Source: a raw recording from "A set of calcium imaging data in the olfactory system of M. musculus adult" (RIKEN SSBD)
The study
The authors use in vivo two-photon GCaMP imaging in adult mice to compare activity during nasal airflow and during odors at several dilutions, in sensory neurons, their axon terminals in olfactory bulb glomeruli, and mitral/tufted cells.

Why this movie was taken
It is one recording of many in that collection, not chosen for what it shows, and may be uneventful. It films olfactory bulb glomeruli (mitral/tufted cell dendrites, inferred) with benzaldehyde 1:2000 (inferred from the file label) under artificial sniffing, one cycle per 0.6 s (inferred). GCaMP brightens when calcium rises; its variant is not recorded. Both panels show the same 457 x 24 µm strip, 0.66 µm per pixel, enlarged 3x. Top: gray fluorescence, fixed contrast, lightly smoothed. Bottom: dF/F against the mean of 36-41 s, 4 µm blur: black no change, red +30%, yellow +80%, white +150% or more, blue -25%, cyan -50%. 260 frames, 0.108 s apart, each the mean of 3 scans, cover 36.0-63.9 s of a 70 s recording. Stimulus times are not recorded; onset near 43 s is inferred from other sampled trials of the series, and the end is unknown. No motion or bleaching correction; detector offset not subtracted.

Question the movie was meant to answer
Does calcium signal in the strip change during the odor trial and, if so, where, when and in which direction?

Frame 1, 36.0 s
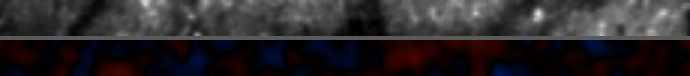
Mitral and tufted cells, the bulb's output neurons, each send an apical dendrite into one glomerulus, where its tuft receives glutamate from the axons of olfactory sensory neurons sharing a single odorant receptor. This strip probably crosses several such tufts: textured GCaMP-bearing neuropil is interrupted by a dark oblique gap near one end and a broader one near the middle, which could be blood vessels or unlabelled tissue between glomeruli. A few compact bright spots may be cell bodies or thick dendrites, but resting brightness reflects indicator amount as well as calcium.

In other work, odor-driven sensory input depolarizes the tufts and calcium enters, while periglomerular and other local interneurons can suppress them, so calcium may rise or fall. Sensory neurons also respond to airflow pressure, so artificial sniffing alone can drive the tufts. The trial asks what benzaldehyde adds to, or removes from, that airflow-driven activity.

Now, about 7 s before the inferred odor onset, the tufts are in their baseline state. Deviations are weak, patchy and of both signs; a slightly raised stretch beside the central gap could be sniff-linked activity or noise, which one frame cannot separate. Because this frame belongs to the reference period, near-zero change does not mean silent cells.

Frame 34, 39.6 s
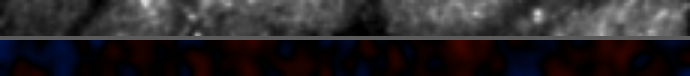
The tufts remain at baseline through about six sniff cycles, yet they are not idle: several glomeruli carry a small calcium rhythm at the sniff period. Neuropil beyond the central gap swings by about 6% either way, with highs near 37.3, 37.9, 38.5 and 39.1 s, the last reaching about +11%. Neuropil before the gap keeps the same 0.6 s beat at about 4-5%, lagging by nearly 0.1 s, and far-end neuropil swings by about 4%, slightly early. By 39.6 s all are back near their mean.

Airflow probably drives this rhythm through pressure-sensitive sensory axons, or through traces of background odor carried with each inhalation. In other work, airflow evoked responses in about half of all glomeruli, with strength differing between them [PMC13116878]. Here too the stretches differ: tufts at the near end and just past the oblique gap swing by only about 1%, too little to call a rhythm.

Because swings are confined to some stretches and texture stays in place, tissue movement is an unlikely cause. This regular, glomerulus-specific beat, rather than random wandering, sets the floor an odor response must exceed.

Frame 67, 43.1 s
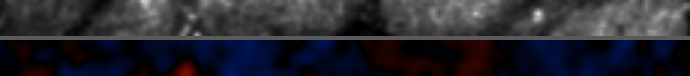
The tufts reach the inferred odor onset still in their baseline state, carrying only the airflow rhythm. Neuropil beyond the central gap rises to about +8% near 41.0 and 41.5 s, +13% at 42.1 s and +10% at 42.8 s, falling to or below its mean between. Neuropil before the gap follows the same 0.6 s beat more weakly and slightly later, so its low at 43.1 s is an ordinary trough. The near end and the stretch past the oblique gap still show almost no rhythm. Their sensory neurons may be less pressure-sensitive, or weaker input may not reach their tufts.

A small recurrent spot beside the thin oblique process before the gap, probably a dendrite, reaches about +15% now and nearly that at 40.2 s. It does not follow the tissue's sideways movement, so brief local calcium entry is possible, but the change is too small and fleeting to interpret. Benzaldehyde may only now be arriving, and sensory transduction and synaptic drive would add delay. Nothing yet exceeds the baseline rhythm.

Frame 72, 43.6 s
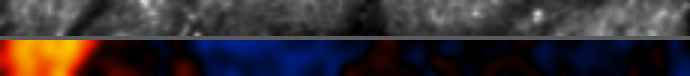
Calcium is surging in one glomerulus, probably the first benzaldehyde response. The tufts at the near end, up to the oblique gap, are flat at 43.4 s, slightly raised at 43.5 s and roughly 50-70% above baseline at 43.6 s. The whole visible stretch rises almost together while its texture stays in place, so a tissue shift is unlikely, and no earlier sniff produced anything comparable. In a companion recording of the same strip with only increased airflow, these tufts never pass about +40%, so odor is probably adding to any airflow effect here.

Probably sensory axons carrying a benzaldehyde-sensitive receptor are releasing glutamate there, depolarizing the mitral and tufted dendrites so that calcium enters through NMDA receptors and voltage-gated channels. The rise stops at the oblique gap, which supports reading that gap as a glomerular border.

The other tufts do not join in. Neuropil beyond the central gap makes its ordinary sniff-sized rise at 43.2-43.3 s and subsides. The dip before that gap, about 8%, falls where the airflow rhythm was due for a trough, so early inhibition is not needed to explain it.

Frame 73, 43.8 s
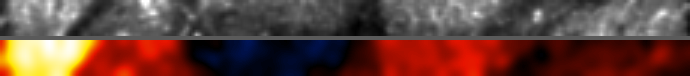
The response is spreading to more glomeruli while the first one keeps climbing. Tufts at the near end go from about 50-70% to roughly 110-150% above baseline in under 0.2 s, so calcium entry there still outpaces removal, allowing for some indicator lag. This is far above what increased airflow alone produces in the same tufts, which points to benzaldehyde.

Two other stretches now join at about +20-25%: the neuropil just past the oblique gap and that beyond the central gap, which was near zero at 43.6 s. Far-end tufts rise only to about +10%. These later, weaker rises need not mean lower affinity for benzaldehyde: in the companion recording, increased airflow alone excites all of these tufts, the far end to about +60%. If airflow also rose in this trial, mechanical drive would contribute. Stray light from the bright glomerulus may add to its neighbour's signal, but not plausibly to the distant one.

Tufts just before the central gap stay slightly below baseline, so the rise is selective rather than a general brightening. Under airflow alone they had reached about +75% within 0.4 s of the first rise, so their silence here may mean that odor delays or opposes their drive.

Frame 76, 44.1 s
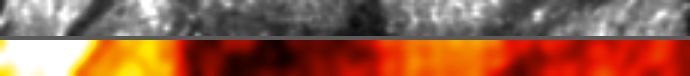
Tufts across most of the strip are now excited, each stretch with its own strength and timing. Calcium at the near end passes the +150% display limit by 43.9-44.0 s, so any peak there is hidden. The stretch just past the oblique gap climbs throughout, from about +20-25% to about +70%, roughly twice the peak that increased airflow alone gives it in the companion recording, so benzaldehyde probably drives it too. It ends abruptly where it meets the quiet tufts, which suggests a second glomerulus with its own input rather than light spilling from its neighbour.

Tufts beyond the central gap reach about +50% by 44.0 s and then level off; far-end tufts reach about +30% and also slow. Calcium entry there may now be roughly balanced by removal as one sniff's input wanes or local inhibition builds. Airflow alone drives both at least as strongly, so this part cannot be credited to odor.

Tufts before the central gap lose their dip and reach only about +10%, though airflow alone had them near +75% this long after onset. Odor may be slowing or opposing their sensory drive, or airflow may not have risen in the same way here.

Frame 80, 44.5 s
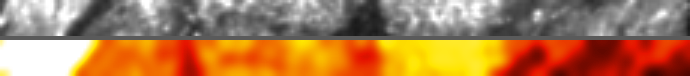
The tufts before the central gap, silent so far, now respond strongly, so this trial excites them only after a delay. They reach just +14% at 44.3 s, then rise together to about +35% at 44.4 s and +55-60% at 44.5 s. A narrow, weaker wedge separates them from the earlier responder past the oblique gap, consistent with a glomerular border.

Tufts beyond the central gap sag to about +40% at 44.2 s, then climb to about +80%. This comes roughly 0.6 s after their first jump, so a second inhalation is probably driving them. In the airflow-only companion recording, tufts on both sides of the central gap rise together within the first sniff. The delay is therefore not this glomerulus's fixed response to airflow; odor could slow or oppose its input at first, or release from inhibition could bring it in. Successive inhalations can recruit growing glutamate input in other work [PMC8059884].

Meanwhile, the stretch past the oblique gap falls to about +50% and far-end tufts to about +23%, so calcium removal outpaces entry there. The near end stays above the display limit; extrapolating its brightness puts its peak near +200% at about 44.4 s.

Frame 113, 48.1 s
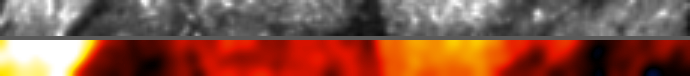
The tufts are now cycling with every sniff while each glomerulus's response decays at its own pace. Tufts before the central gap peak at about +68, +74 and +67% near 44.6, 45.2 and 45.8 s, then at +47, +40 and +36%, falling 15-25 points between sniffs. Those beyond the gap keep the same 0.6 s beat, slightly earlier, with peaks easing from +84% to about +55-60%. Each inhalation probably renews sensory glutamate release, and calcium clears in between.

Tufts just past the oblique gap were strongly but briefly driven: they fall to about +10% by 46.3 s and then swing only between about 0 and +13%. Near-end tufts return to the display limit at each peak but sink to about +115-125% between sniffs. At the far end, the stretch nearest the central responder keeps about +20%, while the rest nears baseline.

The staggered decay argues against odor removal alone; adaptation and inhibition probably differ among glomeruli. Airflow alone produces a similar decay and mean level before the central gap by now, but only half the level beyond it and almost none at the near end, so benzaldehyde's sustained effect is clearest in the latter two.

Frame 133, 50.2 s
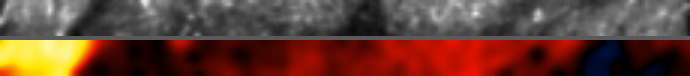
Tuft calcium surges and clears with each sniff, as each inhalation renews sensory input. Beyond the central gap, four successive peaks hold at about +55%, with troughs of about +25-30% between them, so this glomerulus has stopped decaying. Tufts before the gap peak lower, sliding from about +33% to +25%. Near-end peaks fall steadily, from about +150% to +130%, and its troughs from about +110% to +90%. The steady texture makes tissue movement unlikely.

The glomeruli keep a fixed order within each sniff: the near end peaks first, tufts beyond the central gap about 0.06 s later, and those before it about 0.1 s later still. At 49.1 s the near end is already up while tufts before the gap are down near +10%.

Tufts just past the oblique gap show only a small rhythm around +5%, so most of their drive has ended or is suppressed. Small far-end dips recur but are too weak to establish inhibition. In the companion recording, airflow alone also sustains cycling on both sides of the central gap, so these swings do not by themselves show that odor persists; the near end's large swings, almost absent with airflow alone, do favour it.

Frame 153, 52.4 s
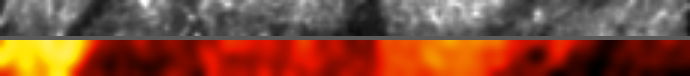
Tuft calcium now cycles more than it decays, except at the near end. Moments one 0.6 s cycle apart, 51.0 and 51.6 s, look nearly alike: near-end tufts are high at about +105-115%, those beyond the central gap are near +35-40%, and those before it are under +10%. By 52.4 s, at a later phase, the near end has fallen to about +80%, while tufts beyond the gap reach about +50% and those before it about +25%. Near-end peaks slide from about +123% to +99%, while peaks on both sides of the central gap hold.

Each inhalation therefore excites the near end first and the tufts before the gap last. The lag between the two sides of the central gap was already present before the odor and also appears with airflow alone, so it reflects those glomeruli's usual sensory timing. The near end's lead, about 0.08 s, is absent with airflow alone, when it peaks in step with the tufts beyond the gap. Benzaldehyde probably advances its input, for example by bringing its sensory axons to threshold earlier in the sniff.

The far-end dip appears at troughs and almost vanishes at 50.5 and 52.4 s, so it may be sniff-linked rather than sustained inhibition.

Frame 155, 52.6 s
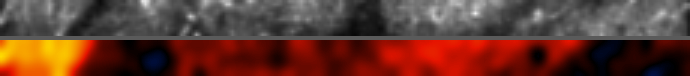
The tufts enter a shared falling phase, with calcium removal outpacing entry in every responding glomerulus and no new drive visible yet. In about 0.2 s, tufts beyond the central gap drop from about +50% to +25%, and those before it from about +24% to +12%. Near-end tufts sink to about +55-65%, their lowest level since the response took off. Texture stays in place and the responding glomeruli lose most, which favours calcium clearance between inhalations over tissue movement.

The near end was already falling while the others peaked, so this trough fits its earlier phase. The other tufts' trough matches their earlier ones, so nothing here yet signals the end of the stimulus; the near end's deeper low continues its slow loss of drive. If the 0.6 s rhythm holds, it should rebound within the next 0.2 s.

Tufts past the oblique gap and at the far end return to baseline, with small patches slightly below. The far-end dip again accompanies a trough, but inhibition, a slight focus change and noise cannot be separated.

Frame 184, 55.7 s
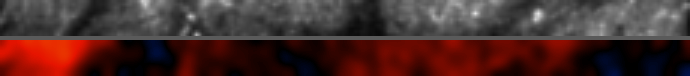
The mitral/tufted dendrites still cycle, but the near-end glomerulus is losing drive fastest. It rebounds on schedule to about +80-85% by 52.8 s, then its peaks decline with every sniff to about +65-70% at 55.2 s. Peaks beyond the central gap stay near +40-50% and those before it near +20-25%. Unequal loss at matched phase points to receptor adaptation or inhibition that differs among glomeruli, rather than bleaching alone. Tufts before the gap still peak last, when the near end is already falling.

Tufts past the oblique gap do the opposite, with small sniff-locked peaks rising from about +11% to +17%. Because their bright neighbour is dimming meanwhile, stray light is an unlikely cause. Their sensory input may be recovering from adaptation or escaping inhibition.

By 55.7 s calcium drops together, to about +25-30% at the near end, +13% beyond the gap and nearly baseline before it. These are lower than any trough since the response began, so either this sniff's trough is unusually deep or the stimulus is ending.

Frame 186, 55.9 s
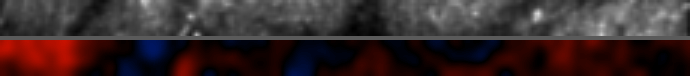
The tufts have now missed an expected sniff-driven surge, so the stimulus has probably ended. At 55.8 s, one cycle after 55.2 s, near-end calcium is only about +20% instead of +65-70%, and tufts beyond the central gap are near +6% instead of +35-40%. By 55.9 s the near end is just under +20% and the tufts beyond the gap lie at baseline, well under their earlier troughs near +25%. Calcium is being cleared with little fresh synaptic entry.

Drive in the airflow-only companion recording of this strip fails at almost the same time, its tufts reaching baseline around 55.8 s. The two trials therefore probably share a timetable, and this collapse could mark the end of odor, of raised airflow or of both. That makes adaptation or a skipped sniff less likely causes.

Tufts before the central gap stay near baseline, and small patches there and past the oblique gap dip slightly, too weakly to show inhibition. The far-end dip fades as the others fall, which weakens its link with sniff troughs.

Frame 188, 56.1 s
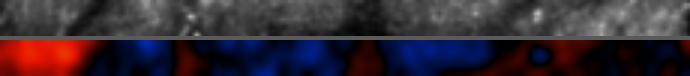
The glomeruli now move in opposite directions: near-end tufts take in calcium again while most of their neighbours sink below baseline. The near end bottoms at about +15-20% at 56.0 s, then climbs to about +25-30%, so some drive survives there. This rise is far below the earlier sniff-driven peaks. Residual benzaldehyde in the mucus, or sensory neurons still firing after the odor, could supply it; airflow alone leaves these tufts at baseline at this stage of the companion recording.

Tufts just beyond the central gap fall from baseline to about 8% below it. Those before the gap and past the oblique gap dip by about 5%, while the far end stays near baseline. The airflow-only recording shows a similar fall at the same time, without any active near-end glomerulus, so lateral inhibition from the near end is not needed. Sensory axons that have just been driven hard are probably giving less resting input, perhaps with lower airflow or local inhibition. The fall is too fast for bleaching, but two moments cannot show a sustained effect, and a slight focus change remains possible.

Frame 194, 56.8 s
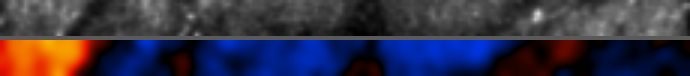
The near-end tufts complete another calcium cycle while their neighbours sink further, so drive has become confined to one glomerulus. Near-end calcium reaches about +30-35% near 56.2 s, sinks to about +20% at 56.5-56.6 s, then climbs to about +50% by 56.8 s. Those two troughs, near 56.0 and 56.6 s, lie one sniff apart, and the new surge exceeds the last. The peak at 56.2 s also comes about 0.2 s ahead of where the earlier rhythm would place it, so the remaining input arrives earlier in the sniff. Lingering benzaldehyde or after-firing of its sensory axons could sustain it.

Tufts beyond the central gap sink to about 15% below baseline and those before it to about 12%, with a shallower fall past the oblique gap. Through this fall, their sniff-linked swings are hard to see. Loss of the rhythm, with steady texture, favours reduced sensory drive over noise, focus change or bleaching. In other work, suppressed tuft calcium nearly always came with reduced glutamate input, giving little support for lateral inhibition [PMC8059884]. The airflow-only recording shows a similar fall without near-end activity, but an afterhyperpolarization or local inhibition could still add.

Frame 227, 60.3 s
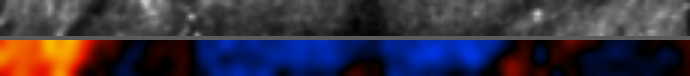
The tufts settle into a split state: one glomerulus is re-excited while those on both sides of the central gap remain suppressed. Near-end peaks build with each sniff, from about +57% at 56.9 s to about +88% at 58.6 s, then shrink to +69% by 59.8 s; at 60.3 s the level is about +45-50%. This is a waxing and waning of drive with 0.6 s swings on top, and each peak comes about 0.2 s earlier in the sniff than during the main response. Nothing like it follows airflow alone, so it is probably an odor after-response: lingering benzaldehyde may drive axons recovering from adaptation.

Tufts before and beyond the central gap hold about 12-16% below baseline for 3.5 s. Their own sniff swings almost vanish, to under 2% from about 5-6% at rest, so airflow no longer reaches them as usual. The neuropil between the central responder and the far end stays slightly raised, which argues against uniform bleaching. A nearly equal suppression follows airflow alone, with a quiet near end, so near-end-driven inhibition is not required; reduced sensory input or slow local inhibition fits better. Tufts past the oblique gap drift from about -8% back to baseline, so recovery also differs among glomeruli.

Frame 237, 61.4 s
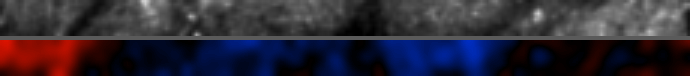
Near-end tufts remain the only clearly excited glomerulus, but their sniff-driven peaks are shrinking. They reach about +47% at 60.6 s, ease to about +30% by 60.9 s, recover to about +44% at 61.1 s, then drop to about +18% by 61.4 s. The two highs lie close to one 0.6 s cycle apart. The last drop is deeper than the preceding trough, so sensory drive may be failing, but this glomerulus rebounded from similar levels near 56.6 s.

Tufts before the central gap stay suppressed, about 12-15% below baseline when the near end is high, about 10% below near 60.9 s and only about 5% below at 61.4 s. This opposite motion need not be inhibition. Their resting airflow rhythm, almost lost after the stimulus, is starting to show again, and they peak about 0.3 s after the near end within each sniff, so the two naturally alternate. Tufts beyond the gap swing less in this interval and are still about 11% below baseline at 61.4 s. Their suppression probably reflects reduced resting input, with separate local inhibition possible. Other tufts wander around baseline.

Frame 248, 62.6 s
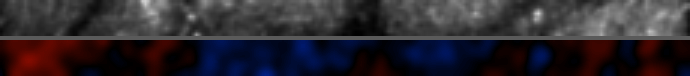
The near-end glomerulus is losing its sniff-linked excitation step by step. Its tufts rebound to about +36% at 61.6 s, sink to about +18% by 62.1 s, reach only +30% at 62.3 s, then fall to about +10% by 62.6 s. The two highs lie one sniff apart and each is weaker than the last, so sensory axons probably still fire with each inhalation but release less glutamate. Fading residual odor or adaptation could explain this.

Tufts on both sides of the central gap are still below baseline, but their airflow rhythm is returning. They are lowest near 62.2-62.3 s, about -12 to -14%, and ease to about -5% at 62.6 s; those beyond the gap also eased to -5% at 61.8 s. These easings fall at the phase of the sniff where the same tufts peaked before the odor. A small airflow input is probably reappearing over a lowered baseline. That explains why they rise as the near end falls without requiring inhibition between them: the near end simply peaks earlier in the cycle. Other tufts hover around baseline.

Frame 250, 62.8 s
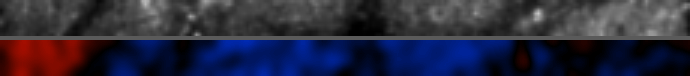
The near-end glomerulus takes in a little calcium again while the rest of the strip sinks, so different glomeruli are at opposite stages of the same sniff. Near-end tufts climb from about +10% to +16%. This comes close to one 0.6 s cycle after the rise at 62.3 s and reaches only about half its height, so sensory axons probably still fire with each inhalation, more weakly each time.

Over the same 0.2 s, tufts on both sides of the central gap fall from about -5% to -10%, not quite as low as at 62.3 s. This is a sniff-linked trough in their returning airflow rhythm, at the phase where they also dipped before the odor. Local interneurons recruited by the near end could deepen it, but the near end's drive has become small while this swing has not, which argues against that as the main cause.

Tufts past the oblique gap and at the far end also dip by 3-5%, so the fall is broad. A small focus change may contribute, but would not readily explain the near end's rise.

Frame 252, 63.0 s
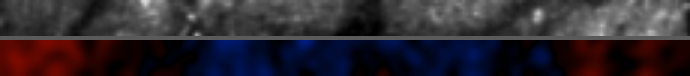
Most tufts take in calcium again just after the near-end glomerulus does, so the brief opposition at 62.8 s dissolves within 0.2 s. Near-end calcium slips from about +16% to +12%, another weak sniff-sized peak passing. Tufts on both sides of the central gap meanwhile ease from about -10% to -5%, still suppressed. Those past the oblique gap return to baseline, and far-end tufts climb from about -3% to +3%, with one patch near +6%.

The relief begins while the near end is still close to its high, which argues against near-end-driven lateral inhibition. A small airflow-driven input arriving later in the sniff fits better, echoing the baseline rhythm of these same tufts, with reduced resting input or steady suppression underneath. The recovery is as broad as the preceding dip, so a slight focus change could contribute, but its timing continues the 0.6 s beat of the preceding sniff.

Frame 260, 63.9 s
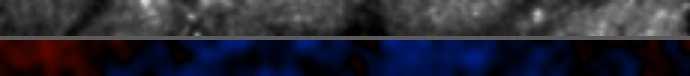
The tufts end the recording with only a trace of excitation in one glomerulus and mild suppression on both sides of the central gap. The last swing repeats the pattern: near-end calcium rises from about +6% to +15% at 63.5 s, one sniff after its previous peak. Tufts on both sides of the gap sink to about -8 to -10% at 63.5 s. Relief to about -3% follows beyond the gap by 63.7 s, and to -4% before it at 63.8 s.

This supports a resting airflow rhythm returning in its original order, with tufts beyond the gap leading those before it. By 63.9 s the near end is back near +6% while tufts beyond the gap sink again, further evidence against simple lateral inhibition from the near end.

Benzaldehyde thus probably drove the near end strongly from about 43.5 s, strengthened its neighbour past the oblique gap and the tufts beyond the central gap, and left a near-end after-response. The excitation before the central gap and roughly 8 s of suppression around it closely resemble what increased airflow alone produces, so they need not be odor effects. Reduced sensory input, interneuron inhibition and some bleaching cannot be fully separated here.

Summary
Mitral and tufted cells collect sensory-axon glutamate in their glomerular tufts; local interneurons shape that drive, and GCaMP reports the resulting calcium. From 36.0 to 43.4 s, tufts around the central gap and at the far end carried only a small 0.6 s sniff rhythm, about 4-7% either way. The near-end glomerulus took off at about 43.5 s, passed +150% by 44.0 s and probably peaked near +200%. Tufts past the oblique gap and beyond the central gap joined by 43.8 s, the far end more weakly, and tufts before the central gap only at 44.4 s.

All then cycled with each sniff while decaying unequally: tufts past the oblique gap were near +10% by 46.3 s, while peaks beyond the central gap held near +45-55% until about 55.4 s. From 56 s, tufts on both sides of that gap fell about 12-16% below baseline and nearly lost their sniff rhythm, which later returned. The near end re-excited, peaking near +88% at 58.6 s before fading to about +6% at 63.9 s. Differing odor sensitivity, airflow sensitivity and adaptation probably produced these courses.

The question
Yes: calcium changed, first upward almost everywhere, then downward in part of the strip. By 44.1 s the near end is beyond the display limit, its neighbour is at about +70%, and the tufts before the central gap have barely responded. At 52.6 s excitation has shrunk unequally; at 60.3 s the near end remains raised while tufts around the central gap are suppressed.

Where, when and in which direction are clear. Attribution is partial. In a companion recording of the same strip, increased airflow alone drove tufts around the central gap to about +85-90% and the far end to +60%, kept the first pair cycling to about 55 s and left a similar suppression. Whether airflow also rose in this trial is not recorded. Odor-specific effects, judged from one trial each, are the large near-end response and after-response, the stronger neighbour past the oblique gap, the roughly doubled sustained level beyond the central gap, and the delay before it.

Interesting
1. Tufts before the central gap responded about 0.9 s after the near end, yet with airflow alone they rose within the first sniff. Odor may at first oppose their input, or they may receive different airflow here. The delay is clear, its cause uncertain. Deliver odor with and without an airflow step, and image sensory axon terminals alongside tufts.

2. Tufts around the central gap stayed suppressed for about 8 s and nearly lost their resting sniff rhythm, with or without odor. Reduced sensory input fits this better than inhibition driven by the active near end, which was quiet in the airflow recording. I am fairly confident of real suppression. Image glutamate at the tufts, then block GABA receptors locally.

3. The near end was re-excited after the others stopped, peaking about 0.2 s earlier in the sniff than before; airflow alone produced no such after-response. Lingering odor acting on axons recovering from adaptation could explain it. I am confident of the event and fairly confident of the phase shift. Record airflow and odor concentration with imaging, and change the sniff period and dilution.

